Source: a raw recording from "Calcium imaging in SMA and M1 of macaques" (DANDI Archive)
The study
The authors image calcium in projection neurons in deep layers of the supplementary motor area (SMA) or primary motor cortex (M1) of rhesus macaques, through implanted gradient-index lenses with a head-mounted one-photon miniscope, at rest and during arm reaching to touchscreen targets.

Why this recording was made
It is one of many, collected to compare activity between rest and reaching and to test for synchrony or repeating sequences. Here awake female macaque F, 5 years old, is at rest with no task; the field is SMA. AAV-delivered GCaMP6f, mainly in projection neurons, brightens as calcium rises with firing. Left: raw fluorescence, mostly out-of-focus glow. Right: same field, dF/F after spatial band-pass, above each pixel's 25th percentile in the clip, from 0 (black) to +1.8% (white); fine speckle is noise, and tissue movement can outline vessels or steady spots. The clip runs 0 to 29.8 s, 150 frames, two raw frames (10 Hz) averaged in each, pixels binned 4x4. The excerpt was placed around one randomly chosen event from the authors' table and may be uneventful. No stimulus; no motion or bleaching correction unless stated; spatial scale not recorded; view may be rotated or mirrored.

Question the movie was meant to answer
Do any SMA neurons show calcium transients at rest, and if so where, when, and together or separately?

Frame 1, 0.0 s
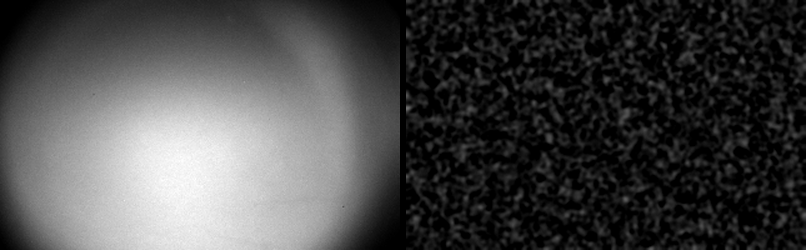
The deep-layer projection neurons of the supplementary motor area send SMA's output to M1, striatum, brainstem and spinal cord, and in other work they fire around the planning, initiation and sequencing of movements. Here they carry GCaMP6f, whose fluorescence rises when spikes open voltage-gated calcium channels and calcium enters the soma. A burst should therefore appear as a cell-sized spot that brightens within a few hundred milliseconds and fades over several tenths of a second to a second or more as calcium is pumped out and unbinds from the sensor. One isolated spike could easily go undetected: in mouse cortex, under typical two-photon population imaging, often fewer than 10% of single spikes are detected (PMC8060029). Because the awake macaque has no task, any transient would reflect ongoing activity from recurrent cortical and thalamic input, or perhaps small unrecorded movements. The movie asks whether such events occur, and whether neurons fire alone or together.

At the start, no neuron stands out as active. The dF/F signal is a fine, even speckle without a compact bright soma, including in the close-up, so any calcium elevation is below the noise. The broad raw glow probably combines GCaMP in out-of-focus cell bodies and neurites with tissue autofluorescence, so it cannot show which cells are firing. These neurons may be silent, firing sparsely, or lying outside the focal plane.

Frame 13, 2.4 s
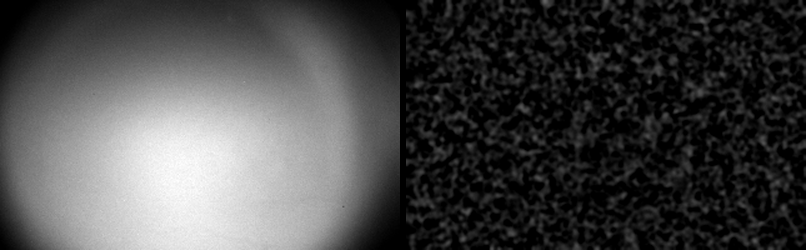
The SMA projection neurons show no confirmed calcium transient over these first 2.4 s, but one weak candidate appears. At 1.4 s a compact, roughly soma-sized spot brightens close to the upper edge of the field, keeps about half its signal at 1.6 s and is then lost. A few spikes in one neuron would give this fast rise and slower fall as calcium is cleared and GCaMP6f releases it. It is only slightly stronger than the largest chance fluctuations, and one short event cannot establish a neuron, so it stays unconfirmed. The faintly brighter patch near the lens edge at 2.0 s is gone 0.4 s later, so I read that one as noise.

Nothing else brightens with the spot, which argues against a large, synchronous burst among the in-focus cells, although the band-pass would remove a broad, diffuse rise in the neuropil. The other neurons need not be silent: deep-layer cells in awake monkeys often fire at modest ongoing rates, and scattered single spikes could add too little fluorescence to rise above this bright background.

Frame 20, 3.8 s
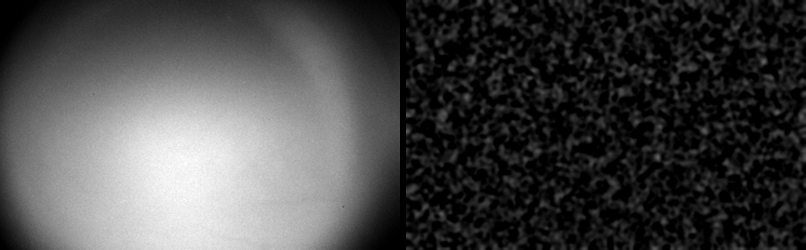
The SMA projection neurons still show no resolvable calcium transient, so by 3.8 s the monkey's resting state has produced no burst large enough for GCaMP6f to report. The strongest candidate, a small patch that brightened faintly at 3.2 s in the upper middle of the field, had sunk back into the speckle 0.2 s later. Calcium extrusion and GCaMP6f unbinding would normally leave a burst visible for longer than that, so I do not count it as a firing neuron, though a very weak response cannot be excluded.

The quiet is compatible with sparse activity: without a movement to prepare, these cells probably receive too little coordinated drive to burst often, and a few spikes would be hard to detect here. The steady raw glow adds nothing about individual cells, and with no events there is nothing yet to test for synchrony.

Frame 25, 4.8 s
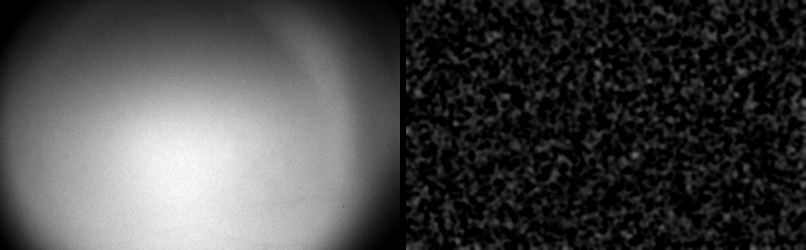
The SMA projection neurons stay without a confirmed calcium transient through 4.8 s, but one possible onset has now appeared. A compact spot just below and beside the centre of the field stands slightly above the speckle at 4.8 s and was absent 0.2 s earlier. If it is a neuron, it has just fired a few spikes, and calcium entering its soma is starting to load GCaMP6f. The sensor's rise takes tens to hundreds of milliseconds, so a burst could first show up this faintly.

A single frame cannot separate that from noise, since equally brief flecks have come and gone before. The test is persistence: slow calcium clearance and sensor unbinding should keep a firing cell bright in the same place for several more frames. Nothing else brightens convincingly with it, so if real, it would be one neuron active alone rather than a shared burst.

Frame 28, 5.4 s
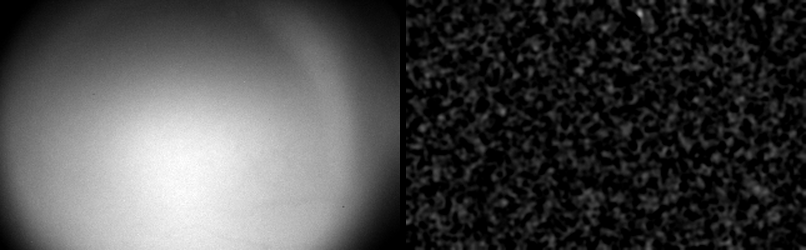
The candidate neuron from 4.8 s did not hold its signal: its spot is back in the speckle by 5.0 s, too fast for calcium clearance and GCaMP6f unbinding after a detectable burst, so I now read that possible onset as noise.

At 5.4 s a brighter compact spot appears near the upper edge of the field, absent 0.2 s earlier. It could be a neuron starting to fire, but it sits directly against a dark gap with a fainter curved edge beyond, and the raw view shows a faint steady speck near this place. A firing soma should brighten without a dark partner, whereas a small shift of the brain under the lens would produce such a pair. Movement therefore seems more likely, probably from breathing, pulse or a small posture change. Brightening that persists and decays in place would favour a neuron instead. No other SMA cell brightens convincingly with it, so there is still no sign of shared activity.

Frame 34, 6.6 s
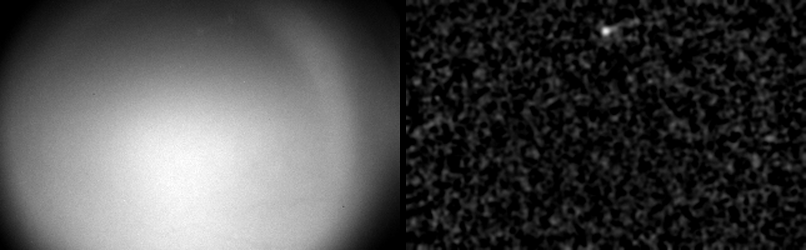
One SMA projection neuron has probably just fired a burst, the strongest candidate so far. At 6.6 s a compact, soma-like spot near the upper edge of the field stands about ten times above the noise. A faint rise at the same place at 6.4 s, no stronger than bright speckle, suggests that calcium began to enter just before. The raw view brightens locally in the same place by about 1%, so the glow around the cell dilutes what is probably a larger change within it. Calcium entering through voltage-gated channels could load GCaMP6f this quickly. A faint extension runs from one side, perhaps a proximal dendrite that also filled with calcium. Its far end approaches a steadily bright structure, however, so slight movement or chance speckle could contribute. The soma has no obvious dark partner, which makes movement less likely there, but persistence and decay in place still need to be seen.

This is not the spot from 5.4 s, which lay closer to the edge and faded by 6.0 s. Dark-and-bright edges elsewhere at 5.6 s support movement for that one. No other cell brightens clearly now, so this neuron appears to be active alone.

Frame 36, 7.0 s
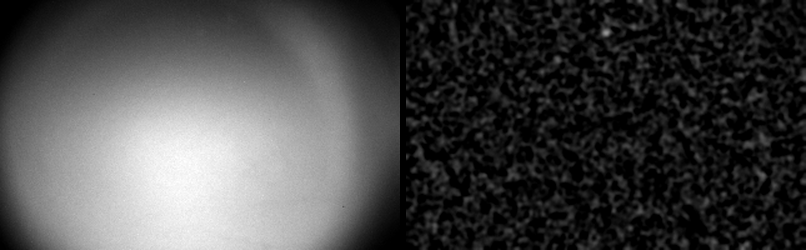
The SMA projection neuron near the upper edge of the field passes the persistence test: it has very probably fired a short burst and is now recovering. Its soma-sized spot stays in place but dims stepwise from 6.6 s through 6.8 s to 7.0 s, when it still stands above the speckle. This rapid rise and slower fall is what GCaMP6f should show if spiking let calcium in briefly, then pumps and exchangers removed it while the sensor released what it had bound. The steady decline gives no sign of a second burst, though a few later spikes could be hidden in it.

The faint side extension is already gone by 6.8 s. A thin dendrite can clear calcium faster than a soma because of its high surface-to-volume ratio, but chance speckle remains as likely. No other cell shares this rise and decay, so the first convincing transient at rest belongs to one neuron, without detectable partners.

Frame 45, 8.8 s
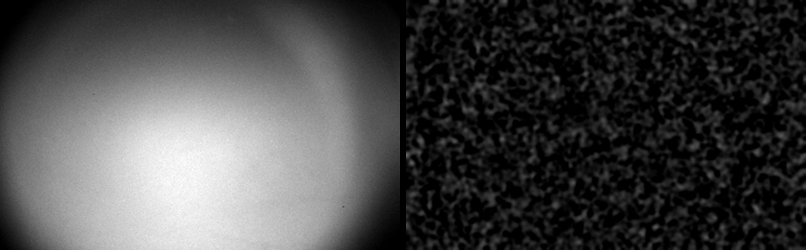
The same SMA projection neuron near the upper edge of the field has very probably fired a second burst and already recovered. Its first transient loses visible contrast by about 7.2 s, although averaging over the soma leaves a weak residue to about 7.6 s, as expected while the last calcium is cleared and unbinds. The soma-sized spot then returns in the same place by 8.0 s, about as bright as at 6.6 s, stays strong through 8.2 and 8.4 s, falls to about half by 8.6 s and is lost by 8.8 s. Holding bright for at least 0.4 s suggests that spiking continued and kept replenishing calcium. Once firing stopped, extrusion and sensor unbinding took the signal below detection within 0.4 s.

Recurrence at one fixed spot, with no dark partner and the tissue almost still from 8.0 to 8.4 s, strengthens the case for a neuron over noise or movement. Recurrent or thalamic input may be re-exciting it, but two bursts do not establish a rhythm. A fleck near the lateral margin at 7.6 s does not persist to 8.0 s, so I see no convincing partner cell.

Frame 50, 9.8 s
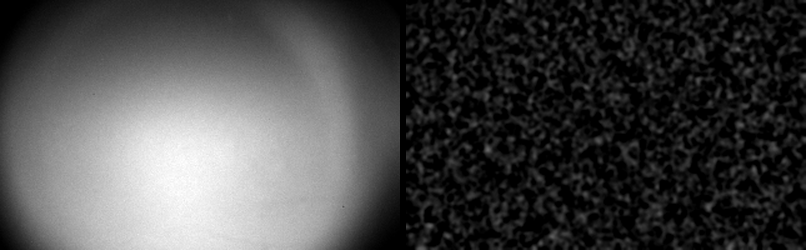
The SMA projection neuron near the upper edge of the field fires no further detectable burst after its second, and no other cell takes over. From 8.8 to 9.8 s its site stays at speckle level, apart from a faint patch at 9.0 s that is no brighter than chance flecks and may be the last of its calcium load. Its somatic calcium has therefore probably returned close to baseline, and any spikes it still fires are too few or too spread out for GCaMP6f to report here. Two bursts within about two seconds followed by at least a second of silence look more like irregular, intermittent drive than a steady rhythm, though one pause is thin evidence.

Faint flecks near the lateral margin at 9.2 s and at the lower edge at 9.6 s each disappear by the next frame, faster than the roughly 0.4 s over which the active neuron's signal faded, so I read them as noise. With no second cell active, there is still no sign of shared firing.

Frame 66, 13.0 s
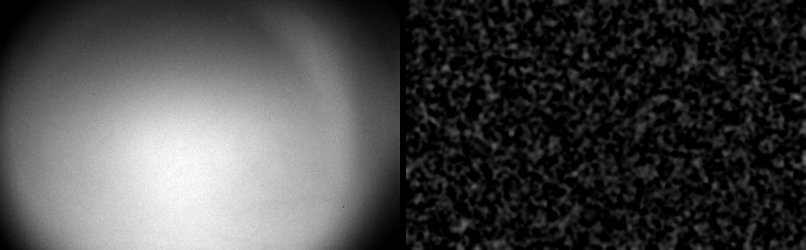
The SMA projection neurons stay below detection from 9.8 to 13.0 s, so the cell near the upper edge of the field has now gone more than four seconds since its second burst without returning. Its site stays at noise level at every 0.2 s step, so a transient as large as either earlier burst did not occur. Two bursts close together and then a long pause fit clustered, intermittent drive better than a regular rhythm. Probably its synaptic input has fallen, leaving only scattered spikes that add too little calcium for GCaMP6f to report.

No second neuron is recruited. A faint curved streak near the middle of the field at 13.0 s is broader than a soma and barely exceeds the speckle. It could be noise or a slight tissue shift outlining a vessel, so I do not count it as firing.

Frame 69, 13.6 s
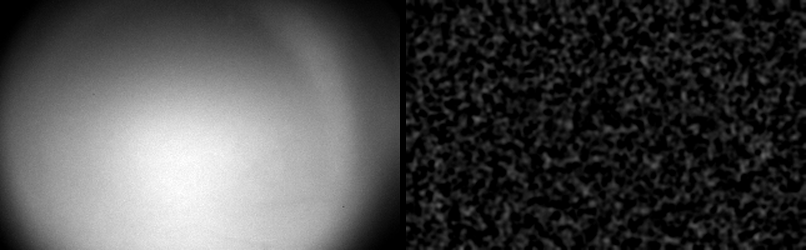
The SMA projection neurons remain without a detectable calcium transient from 13.0 to 13.6 s, and the cell near the upper edge of the field has now been quiet for nearly five seconds. Here every 0.2 s step was checked, so a burst like either of its earlier two should not have slipped through. Its soma is probably near resting calcium, with any remaining spikes too sparse for GCaMP6f to show above the background glow.

The curved streak near mid-field at 13.0 s is gone by 13.2 s. That is faster than the active neuron's signal faded, which supports noise or a momentary tissue shift over firing. A fleck near the lateral margin at 13.4 s is likewise lost by 13.6 s. With no cell active, this stretch cannot test synchrony; it shows only that detectable bursts are sparse so far in this resting field.

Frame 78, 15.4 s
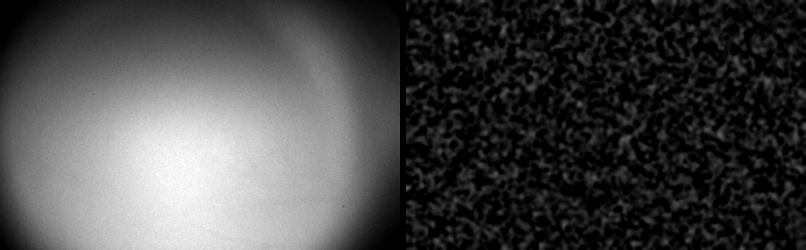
The SMA projection neurons produce no convincing calcium transient from 13.6 to 15.4 s, but the brain briefly shifts under the lens. At 13.8 and 14.0 s a short bright streak appears close to the upper edge, in the same place as the mark from 5.4 s, while a steadily bright structure beside it dims strongly; both are back to normal by 14.2 s. Faint edges elsewhere in the field sharpen at the same moment. Calcium entry cannot darken a neighbouring patch, so the same displacement has probably recurred, perhaps with breathing, swallowing or a posture change. The bursting neuron's own site lies apart from this pair and stays at noise level throughout, so the movement neither mimics nor accompanies a burst in it.

A thin streak just below mid-field at 15.4 s is also weak and not soma-shaped. It was absent 0.2 s earlier, so only persistence would make it a candidate. No group of cells rises together, leaving one intermittently bursting neuron as the only well-supported activity.

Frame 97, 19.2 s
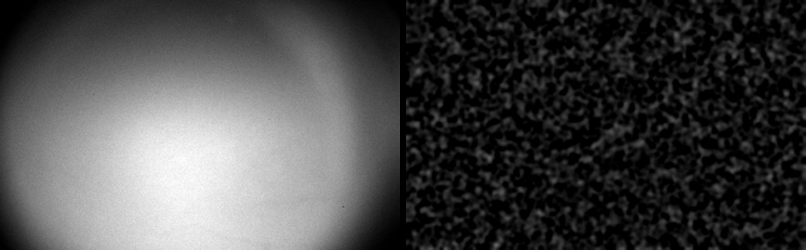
The SMA projection neurons show no confirmed calcium transient from 15.4 to 19.2 s, and the cell near the upper edge of the field stays at noise level at every step. Its drive has probably stayed low, with any scattered spikes adding too little calcium for GCaMP6f to report.

One weak candidate appears elsewhere. Near the lateral margin a diffuse patch emerges around 16.0 s, is clearest at 16.2 s and fades over 16.4 and 16.6 s while staying in about the same place. The tissue is nearly still then, and slow fading in one place is what a neuron somewhat out of focus would show as it clears calcium. The patch is only modestly stronger than chance fluctuations, and this dim edge is noisy, so I leave it unconfirmed. If real, this cell was active while the first neuron was quiet.

The mid-field streak from 15.4 s leaves only a faint, shapeless residue through 16.0 s, within what noise produces. Another faint, oblique streak lies close by at 19.2 s. Neither is soma-shaped, and a vessel edge or speckle could explain both. No cells brighten together, so there is still no evidence of synchrony.

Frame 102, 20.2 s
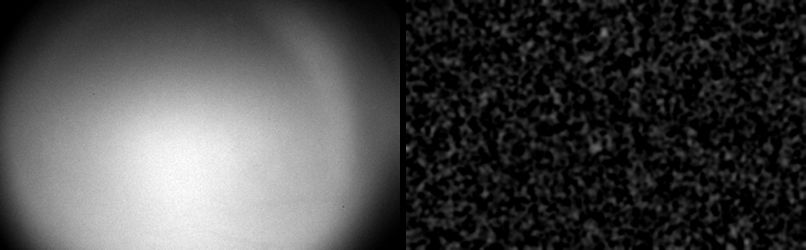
The SMA projection neurons show no confirmed transient from 19.2 to 20.2 s, but the interval ends with two possible onsets. At 20.2 s a compact, soma-sized spot appears near the upper edge, in the same place as the intermittently bursting neuron to within a fraction of its width, and a second appears just below mid-field; neither stands out at 20.0 s. If both are somata, spike-driven calcium entry has just begun to load GCaMP6f in two cells within one 0.2 s step, the first hint of shared activity. The tissue is almost still at this moment, so a brain shift is unlikely, but chance speckle could explain either spot. Persistence and decay in place would favour firing, and even then one coincidence would not establish synchrony.

The faint mid-field signal at 19.2 s continues as small patches at 19.4 and 19.6 s that stay within about a soma's width of one another, then vanishes by 19.8 s. An out-of-focus neuron clearing calcium could look like this. The signal is barely stronger than chance fluctuations and changes shape at each step, so I leave it unconfirmed.

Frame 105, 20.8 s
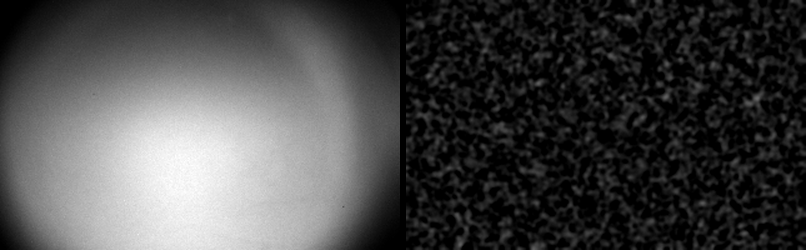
A single SMA projection neuron near the upper edge of the field has very probably fired a brief, weak burst and is already recovering. Its soma-sized spot, first seen at 20.2 s, stays in place and strengthens at 20.4 s, is fainter by 20.6 s and has lost visible contrast by 20.8 s, although averaging over the soma still leaves a slight residue. Calcium entry for a few tenths of a second followed by extrusion and sensor unbinding would give this course. It resembles the first burst at 6.6 s, at about half its height. The spot coincides with the earlier bursts and the tissue is almost still at 20.2 and 20.4 s, so this is probably the same intermittently bursting cell after a long quiet spell, although a close neighbour cannot be fully excluded.

The spot below mid-field vanishes by 20.4 s, so I withdraw it as a second active cell, and with it the hint of shared firing at 20.2 s. A patch below the upper spot at 20.6 s is also lost within 0.2 s. A small bright patch toward the lateral margin at 20.8 s is untested, and only persistence would suggest another neuron.

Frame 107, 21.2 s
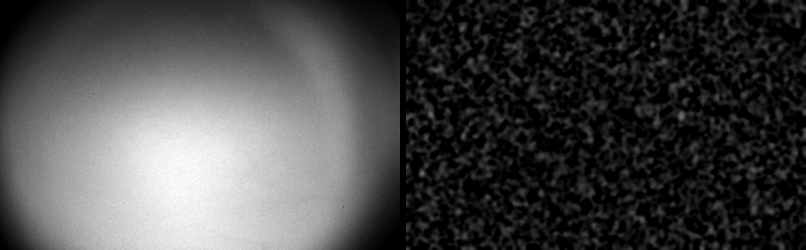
The SMA projection neurons return to undetectable activity after the weak burst at 20.2 to 20.4 s, and no second cell joins in. The site near the upper edge of the field stays within the speckle at 21.0 and 21.2 s, so that neuron has probably cleared its calcium load. Unlike its pair of bursts between 6.6 and 8.4 s, this one has no visible follow-up so far.

The bright patch toward the lateral margin at 20.8 s is gone by 21.0 s, which removes it as a partner cell. A compact spot near mid-field at 21.0 s is likewise lost by 21.2 s, when a smaller one appears some distance to its side. A firing soma would stay in one place while GCaMP6f released its calcium, so these are best read as separate noise flecks, although the newest still lacks a persistence test.

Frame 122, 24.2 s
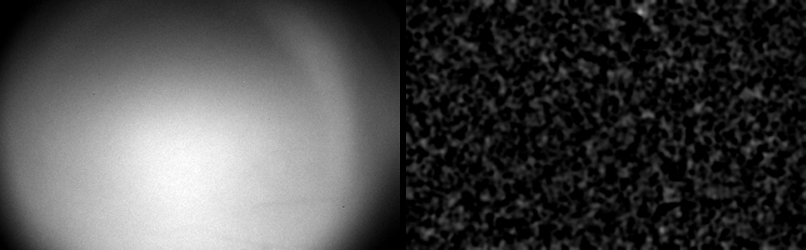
The brain has probably shifted slightly under the lens at 24.2 s, after three seconds in which the SMA projection neurons gave no convincing transient. A bright spot appears close to the upper edge of the field, beginning weakly at 24.0 s, with a dark patch directly beneath it that deepens over the same two steps. This is the pair already seen at 5.4 and 14.0 s, in the same place, so one steadily bright structure has been displaced again. Broader patches and dark-edged bands appear elsewhere at the same moment, and in the raw view a thin, vessel-like line low in the field looks more distinct. Scattered changes of this kind fit tissue displacement, perhaps from breathing, swallowing or a posture change, better than several cells firing together.

The intermittently active neuron lies several soma widths away, and its own site stays at noise level at 24.0 and 24.2 s, so this movement does not coincide with a burst in it. The tissue was also almost still during the weak 20.2 s event, which the movement therefore does not call into question. The fleck from 21.2 s is gone by 21.6 s, so it was not a second neuron.

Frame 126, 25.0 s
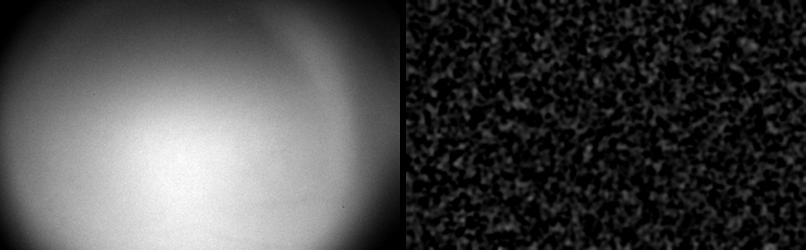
The SMA projection neurons stay undetectable while the brain settles back to its earlier position under the lens over about half a second. The spot close to the upper edge at 24.2 s is much fainter by 24.4 s, but the dark patch beneath it is still strong then, and the field as a whole remains displaced. The dark patch clears by 24.6 s, with a slight displacement still measurable, and everything is back by 24.8 s. A bright mark and its dark partner relaxing together while the whole field returns is what a reversing tissue shift produces. Calcium clearance from a neuron would dim one bright soma without a neighbouring dark patch filling in. I therefore do not count 24.2 s as a burst.

From 24.4 to 25.0 s the intermittently active neuron's site stays within the speckle at every step. Small flecks toward the lateral margin change position at each step, as noise would. No cells brighten together, so nothing here suggests synchrony.

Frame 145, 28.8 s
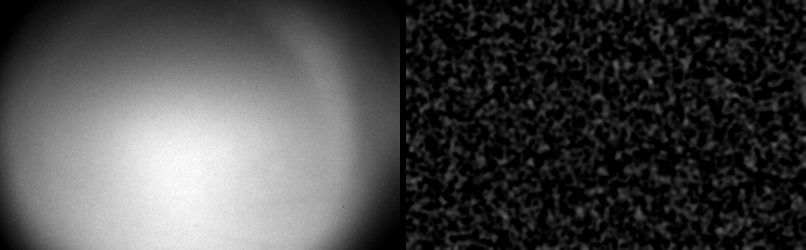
The SMA projection neurons show no convincing calcium transient from 25.0 to 28.8 s, and the intermittently bursting cell near the upper edge of the field does not return: its site stays at noise level at every 0.2 s step. Its drive has probably stayed low, leaving any spikes too few for GCaMP6f to report. A burst even as weak as the one at 20.2 s should have been seen.

A tiny bright point appears in the upper-middle part of the field at 28.8 s, matched by a fine speck in the raw view. It is much smaller than the soma-sized spot at 6.6 s, and the raw speck is a single picture element that has flickered at this same place since early in the clip, so it is a camera defect and not a neuron. Faint patches toward the lateral margin do not recur in one place, and no cells brighten together, so synchrony remains unsupported.

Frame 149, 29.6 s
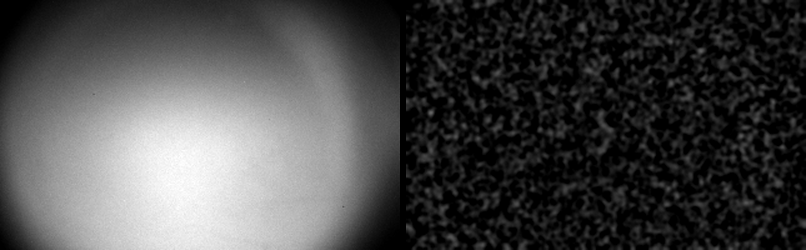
The SMA projection neurons reach the end of the clip without another confirmed calcium transient. A short, faint streak in the upper-middle field at 29.2 s is lost by 29.4 s, too quickly for calcium clearance and GCaMP6f unbinding after a detectable burst. At 29.6 s a curved streak appears near mid-field, resembling the one at 13.0 s; its elongated shape fits a vessel edge revealed by slight movement, or chance speckle, better than a soma.

Over these 30 s of rest, the best-supported activity is one neuron near the upper edge, bursting at 6.6 s, again around 8.0 to 8.4 s, and more weakly at 20.2 to 20.4 s. Weak signals at 1.4, 16.2 and 19.0 to 19.6 s, each in a different place, may be other cells but are barely above chance. None of them coincided with that neuron's bursts or with one another. Detectable firing was therefore sparse and apparently solitary, but unseen single spikes and out-of-focus cells leave weaker synchrony untested.

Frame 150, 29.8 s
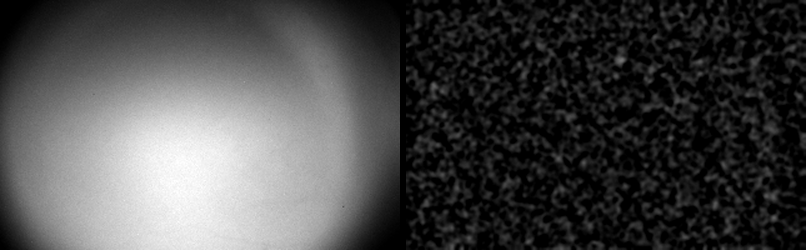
The SMA projection neurons end the clip without a confirmed new transient, but one possible onset appears in the last frame. At 29.8 s a compact, roughly soma-sized spot stands slightly above the speckle in the upper-middle field, having been absent 0.2 s earlier. A few spikes could have just let calcium into one soma and begun loading GCaMP6f. However, the spot is faint, the raw glow shows no clear counterpart, and similar flecks have repeatedly vanished within a frame. With no later frame to show whether it persists and decays in place, I leave it unconfirmed and do not assign it to the earlier bursting neuron.

The curved mid-field streak from 29.6 s is already gone, too fast for calcium clearance after a detectable burst, which supports noise or slight movement. No other cell brightens convincingly alongside the new spot, so the overall reading stands: sparse, apparently solitary bursting at rest, with no evidence of synchrony.

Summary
SMA deep-layer projection neurons carry the area's output to M1, striatum, brainstem and spinal cord. When they spike, calcium enters through voltage-gated channels and GCaMP6f brightens; extrusion and sensor unbinding then dim it. Through 6.2 s no neuron gave a confirmed transient. At 6.6 s one soma-sized spot near the upper edge of the field brightened, after a faint rise at 6.4 s, held its place and fell to about half by 7.0 s, very probably a short burst. The same site was bright again from 8.0 to 8.4 s, at about half by 8.6 s and lost by 8.8 s, as if renewed spiking had briefly replenished calcium. The local rise was only about 1% of the raw glow. Nearly twelve quiet seconds followed, checked at every step. A weaker burst, about half as high and very probably in the same cell, came at 20.2 to 20.4 s with the tissue almost still. Bright marks at 5.4 to 5.8, 13.8 to 14.0 and 24.0 to 24.6 s, each with a dark partner, were the same steady structure displaced by tissue movement. Ongoing synaptic input probably drove this sparse firing.

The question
Partly answered. At least one SMA neuron very probably shows calcium transients at rest: it lies near the upper edge of the field and is active at 6.6 to 7.0 s, 8.0 to 8.6 s and, more weakly, 20.2 to 20.6 s. The 6.6 s frame shows it best, against noise-level signal at 0.0, 13.6 and 24.2 s. It appeared to act alone; the possible partner at 20.2 s was gone by 20.4 s. Weak signals at 1.4 s (near the upper edge), 16.0 to 16.6 s (lateral margin) and 19.0 to 19.6 s (mid-field) are slightly stronger than chance and may be other cells, each firing separately; the spot at 29.8 s cannot be tested. Other resting clips from this animal show several clearly active neurons, so the method can reveal more than one cell. Synchrony is therefore unsupported here but not excluded: single spikes, out-of-focus cells and diffuse neuropil signals could be missed.

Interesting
First, the neuron burst twice within about two seconds, then showed no event for nearly twelve. This could mean clustered recurrent or thalamic drive, or changes in excitability. Confidence is low with so few events; inter-event intervals from longer recordings, compared with a random-firing model, would test it.

Second, a faint extension beside the soma at 6.6 s was largely gone by 6.8 s, before the soma faded. It could be a proximal dendrite filling with calcium and clearing faster; brightly active cells in another clip from this animal have similar thin processes. Confidence is low, because it was not clearly repeated in later bursts and its far end approaches the steady structure that moves. Averaging unbinned frames across many events, or two-photon imaging, would show whether it recurs.

Third, the three tissue shifts were alike in place and sign and each lasted about half a second, as if one small act such as swallowing or a posture change had repeated. None coincided with a burst; the first ended about half a second before the 6.6 s burst, but the other two were followed by none, so coupling is unsupported. Motion registration with simultaneous EMG, video and respiration recording could identify the movement.

